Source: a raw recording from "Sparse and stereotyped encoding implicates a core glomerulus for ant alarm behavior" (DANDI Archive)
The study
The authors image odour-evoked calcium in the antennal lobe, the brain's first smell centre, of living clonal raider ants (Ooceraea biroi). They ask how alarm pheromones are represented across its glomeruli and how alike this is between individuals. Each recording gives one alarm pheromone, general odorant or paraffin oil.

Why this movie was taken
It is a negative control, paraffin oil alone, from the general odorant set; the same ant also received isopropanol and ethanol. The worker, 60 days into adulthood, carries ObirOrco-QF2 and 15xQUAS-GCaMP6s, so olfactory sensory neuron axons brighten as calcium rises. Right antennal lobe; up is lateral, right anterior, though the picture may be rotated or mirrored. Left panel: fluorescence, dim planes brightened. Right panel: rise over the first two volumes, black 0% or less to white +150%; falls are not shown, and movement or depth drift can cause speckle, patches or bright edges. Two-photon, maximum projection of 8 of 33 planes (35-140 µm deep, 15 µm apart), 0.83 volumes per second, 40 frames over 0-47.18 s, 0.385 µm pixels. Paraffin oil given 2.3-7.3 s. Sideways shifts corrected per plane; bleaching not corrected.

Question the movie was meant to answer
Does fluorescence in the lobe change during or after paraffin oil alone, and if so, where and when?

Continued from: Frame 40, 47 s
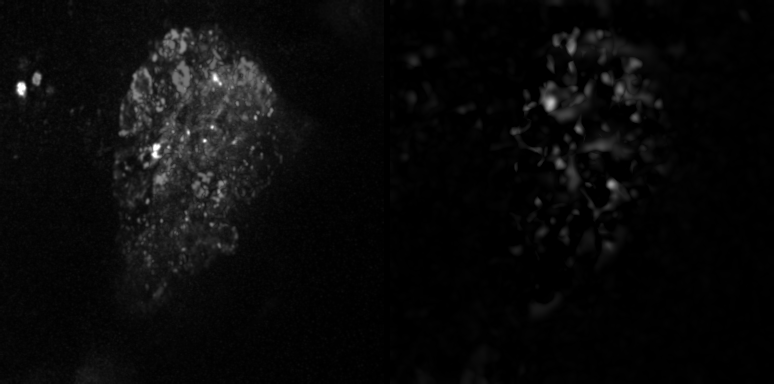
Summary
Olfactory receptor neurons carry input from the antenna into the glomeruli of the antennal lobe, and GCaMP6s in their axons reports calcium entering when they fire. The lobe looked nearly quiet in the first two volumes, partly because they define its baseline. As paraffin oil began at 2.3 s, the tissue shifted and a slanting central band rose, reaching about 55% near 5 s and gone by 7 s. The lobe was most displaced near 4 s.

From 8 s, scattered rises came and went together: present at 8-11, 13-15, 18-21 and 23-24 s, mostly gone at 12, 16, 22 and 25 s. Terminals changed form at the same steps, so depth movement of the lobe, rather than firing, probably caused most rises. Smaller shifts followed until about 36 s. From about 31 s, and strongly at 38-41, 44 and 46-47 s, the lobe moved in what looks like the opposite direction, with partial returns at 39, 42 and 45 s, and it was still displaced at the end. Resting fluorescence also fell, by about 15% overall by the end and by about a third in the medial lobe, much more than laterally, so labelled terminals probably left view in addition to any bleaching.

The central band recurred at 17, 22, 25 and 45-46 s without oil, at no more than about half its strength. No glomerulus showed a sustained rise clearly tied to delivery.

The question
The movie answers this partly. Fluorescence does change during and after paraffin oil, but I cannot attribute any change to the oil. During delivery, the central band (2-6 s) is the main candidate, with a small posteromedial patch rising and falling alongside it. Its return at 17, 22, 25 and 45-46 s weakens that link, and so does its early start: isopropanol in this same ant raised glomeruli only from about 5 s and kept them up for about 10 s. The delivery band was, however, the strongest and longest, so a contribution from delivery is not excluded. The rises at 8-11 s vanish at 12 s as terminals regain their form, which argues against an off-response. The strongest late rises (41, 44 and 46-47 s) accompany structural change. Two other ants given oil alone also show scattered rises that outlast delivery. A large, lasting response is therefore unlikely, but movement could hide weak or brief ones, and one trial cannot separate oil from its delivery or spontaneous activity.

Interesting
1. The slanting central band recurs in roughly one place, and not as a simple function of lobe position: the terminals looked almost the same at 42 and 45 s, and at 7 and 17 s, yet the band was absent at the first time of each pair and present at the second. Spontaneous firing in a group of axons is at least as likely as a brief shift exposing a tract or tissue edge in one plane; I cannot separate them. Faster single-plane imaging with a calcium-independent red marker in the same axons would.

2. The lobe shifts repeatedly, about every 5 s early on, then less regularly and in a different direction. Muscle contraction or internal pumping might drive this. Movement itself is likely, but its rhythm and cause are uncertain, because slow sampling can disguise faster motion. Filming the ant's antennae, mouthparts and abdomen during faster imaging would test it.

3. Some glomeruli look ring-like, with dim centres (0 and 25 s). Receptor axons may end mainly in the outer rim, as seen for antennal axons stained in honeybees (PMC4148592), leaving the core to other neurons. My confidence is moderate to low, since projection and depth alter the outlines. High-resolution stacks of fixed lobes, with receptor axons and synapses both labelled, would test it.

